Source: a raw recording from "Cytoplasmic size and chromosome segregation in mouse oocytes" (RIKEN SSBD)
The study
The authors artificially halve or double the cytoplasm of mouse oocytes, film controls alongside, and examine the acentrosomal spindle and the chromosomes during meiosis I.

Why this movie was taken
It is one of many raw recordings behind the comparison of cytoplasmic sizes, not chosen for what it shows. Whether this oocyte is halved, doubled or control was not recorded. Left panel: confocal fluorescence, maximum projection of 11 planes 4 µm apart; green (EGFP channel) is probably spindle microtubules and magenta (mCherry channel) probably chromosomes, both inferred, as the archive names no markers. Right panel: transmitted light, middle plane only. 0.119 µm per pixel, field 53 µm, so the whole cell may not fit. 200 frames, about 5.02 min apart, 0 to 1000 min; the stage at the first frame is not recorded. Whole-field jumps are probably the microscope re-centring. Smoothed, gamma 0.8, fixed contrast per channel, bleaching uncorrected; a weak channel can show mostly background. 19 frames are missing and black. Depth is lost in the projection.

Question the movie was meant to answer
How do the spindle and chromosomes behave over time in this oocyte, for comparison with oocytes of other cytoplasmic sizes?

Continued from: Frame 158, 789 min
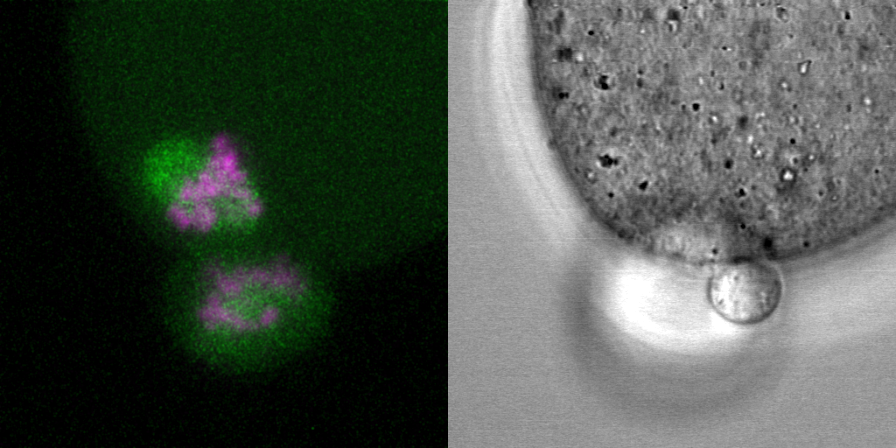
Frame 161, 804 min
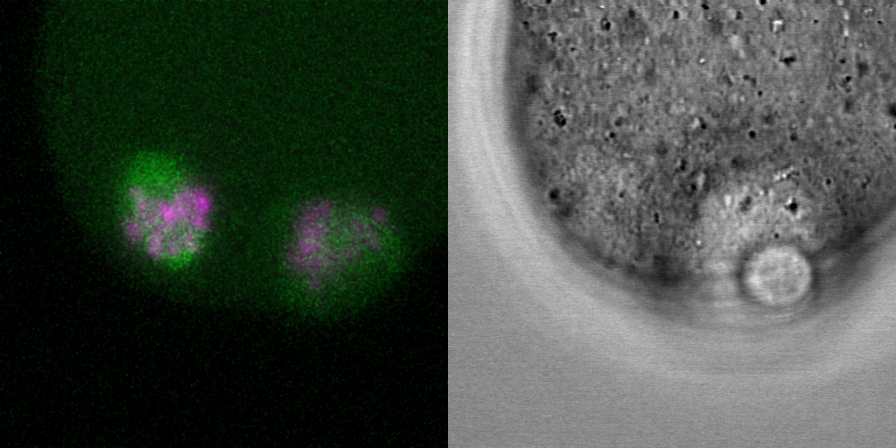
The oocyte is making its meiosis II spindle more clearly bipolar, although its chromosomes have not yet formed a plate. The dense microtubule cap persists at one end, and by 804 min a smaller patch extends beyond the chromosomes at the opposite end, where the pole was faint. Microtubule sorting by kinesin-5 and pole-focusing motors probably builds this second pole, though tilt could also expose it. The chromosomes change from a triangular cluster to a broad, lumpy group about 9–10 µm across, so the congression suggested at 789 min is not confirmed. The spindle now looks only about 14 µm long, through compaction or tilt.

The polar-body chromosomes separate from the spindle in projection, from about 13 to 20 µm, as the polar body increasingly overlaps the oocyte outline. The oocyte is probably rolling, perhaps with some polar-body or spindle drift, so this gives no firm evidence of abscission. The polar-body chromatin stays dim and scattered, without a clear bipolar spindle.

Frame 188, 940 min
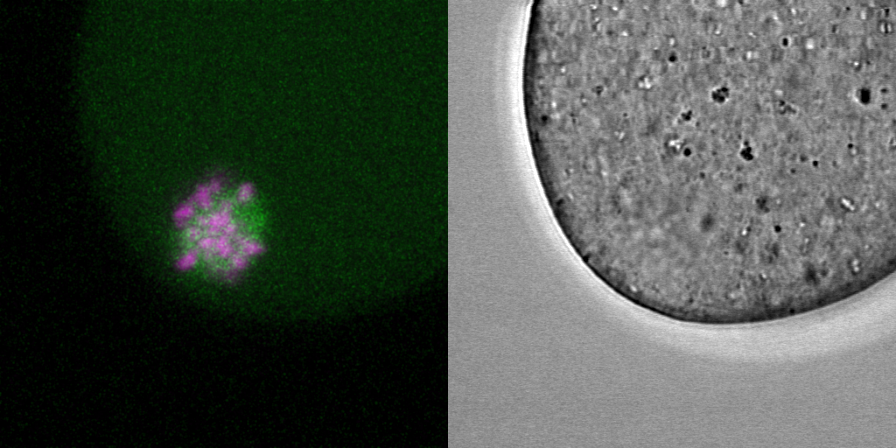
The oocyte has probably brought its meiosis II chromosomes to, or close to, a metaphase II plate, about 15 h after nuclear breakdown. By 809–814 min microtubules lie on both sides of a chromosome band about 7 µm deep, confirming that the second spindle, about 15 µm long, is bipolar and supporting congression more firmly than at 804 min. The same cap-band-cap layout persists to about 889 min, one cap always the larger, while the band grows irregular and deeper, with single chromosomes straying toward the larger cap; tilt or loose alignment could do this. From 899 min this side view gives way to a round field of separate chromosomes over the microtubules, and the field remains about 11 µm across at 940 min. An end-on turn explains this best, although loss of alignment remains possible.

No two sets move apart, so centromeric cohesin probably still holds sister chromatids together. In other mouse oocytes Emi2 then restrains APC/C until fertilization, but this recording cannot yet distinguish such arrest from late prometaphase.

The spindle stays about 3 µm from the cortex in a granule-poor zone. The polar body's chromosomes leave view by 819 min, probably through rolling or refocusing, so abscission remains unproven.

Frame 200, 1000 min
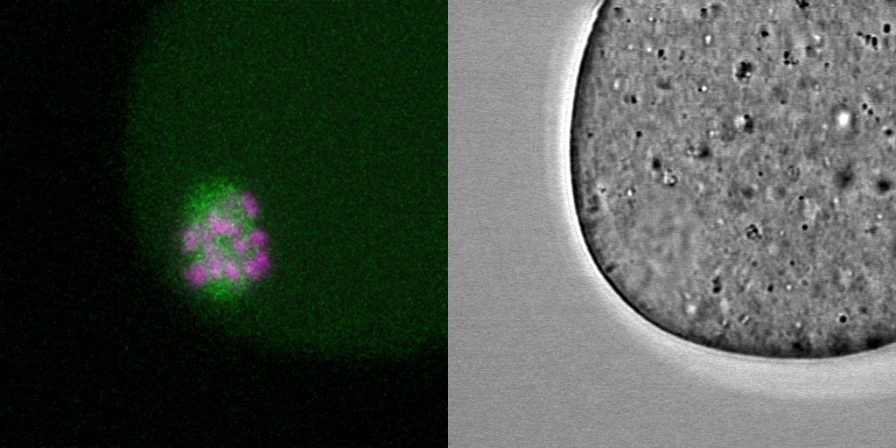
The oocyte is probably holding at metaphase II as the recording ends, about 16 h after nuclear breakdown and 6 h after anaphase I began. Its chromosomes stayed in a round field until about 960 min, seen end-on. From 970–980 min microtubules emerged beyond them, and by 990 min the spindle was about 15 µm long, with microtubules on both sides of a chromosome band about 11 µm wide and roughly 8–10 µm deep. This return toward side view supports the earlier end-on reading over lost alignment.

At 1000 min the chromosome field looks deeper again while microtubules remain at both ends, probably an oblique view, though some chromosomes may sit off the plate.

No sister sets separate during the roughly 190 min since bipolarity became clear. That lasting hold favours Emi2-type arrest over late prometaphase without proving it. The spindle still lies within a few micrometres of the cortex, poised to expel a second polar body if fertilized. The first polar body stays out of view, so abscission is never settled.

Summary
Driven probably by rising CDK1, this mouse oocyte left prophase arrest, completed meiosis I and entered meiosis II without visibly rebuilding a nucleus. The germinal vesicle, intact at 15 min, was gone by 20 min. Chromatin compacted by 40 min, and presumed microtubules surrounded it by 50 min, consistent with chromosome-guided assembly without centrosomes. The spindle became bipolar by 151–156 min and the bivalents formed a band by 181–191 min. The oocyte then held a metaphase I-like spindle for about seven hours while the spindle repeatedly turned in view. Homologues separated between 618 and 628 min, probably after APC/C released separase, and reached about 16 µm apart by 633 min, when the cortex began to bulge. The polar body was formed by 648 min and separation stopped near 26 µm by 658–663 min. The oocyte dismantled its half of the midzone from about 698 min, built a new microtubule mass by 729 min and had a clearly bipolar second spindle by 809–814 min. It was probably holding metaphase II at 1000 min.

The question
The movie answers partly. It clearly shows the order and timing of one meiosis I: bipolar assembly (151–156 min), congression (181–352 min), long metaphase, synchronous anaphase (by 628 min) and polar body formation (633–648 min). No laggard remained obvious after 638 min. Spindle length was about 19 µm in side view (412–432 min), but tilt and projection limit measurements of length, plate depth and peripheral bivalents. Correct segregation is not shown, because kinetochores are unlabelled and chromosomes cannot be counted after anaphase. The visible arc fits a cell about 57 µm across. Another oocyte filmed the same day (L5) is about 71 µm across, so this one would hold roughly half its volume if both are near-spherical; a halved cell is plausible but not recorded. Anaphase came about 10 h after nuclear breakdown here, about 9 h in a second small oocyte (L30, about 55 µm) and about 6 h in the large one. Three cells cannot show that volume caused the difference. Continuous tracking across recentring at 40–60 min is likely, not certain.

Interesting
1. The two halves of the midzone behaved differently. By 714 min the oocyte half was dim while the polar-body half stayed bright. The same order appears in both same-day oocytes, and fixed mouse oocytes show unequal midzone halves (PMC10654508), so this is probably a normal feature of asymmetric division rather than of this cell. Cytoplasmic factors such as CDK1 activity may differ across the neck. The difference is clear, the cause a guess. A CDK1 activity sensor imaged in both compartments would test it.

2. The spindle reached the cortex in two steps. Its chromosomes moved from about 13 to 11 µm deep at about 490–540 min and then held there. After anaphase began its middle moved about 10 µm further, to the oocyte surface, by 648 min as the axis swung outward. A second, post-anaphase actin-driven step is known in mouse oocytes (PMC6168559). The late step is clear; the early one is moderate to low confidence because the cell rolled. Tracking in three dimensions with fiducial beads, with and without actin inhibitors, would help.

3. An 8 µm sphere with granules but no obvious chromosomes sat beside the polar body from 643 min. It may be a bleb pinched off by cortical contraction during cytokinesis, or a fragment from earlier manipulation. Its presence is clear, its origin is not. Full-volume imaging with membrane and myosin markers before anaphase would distinguish these.

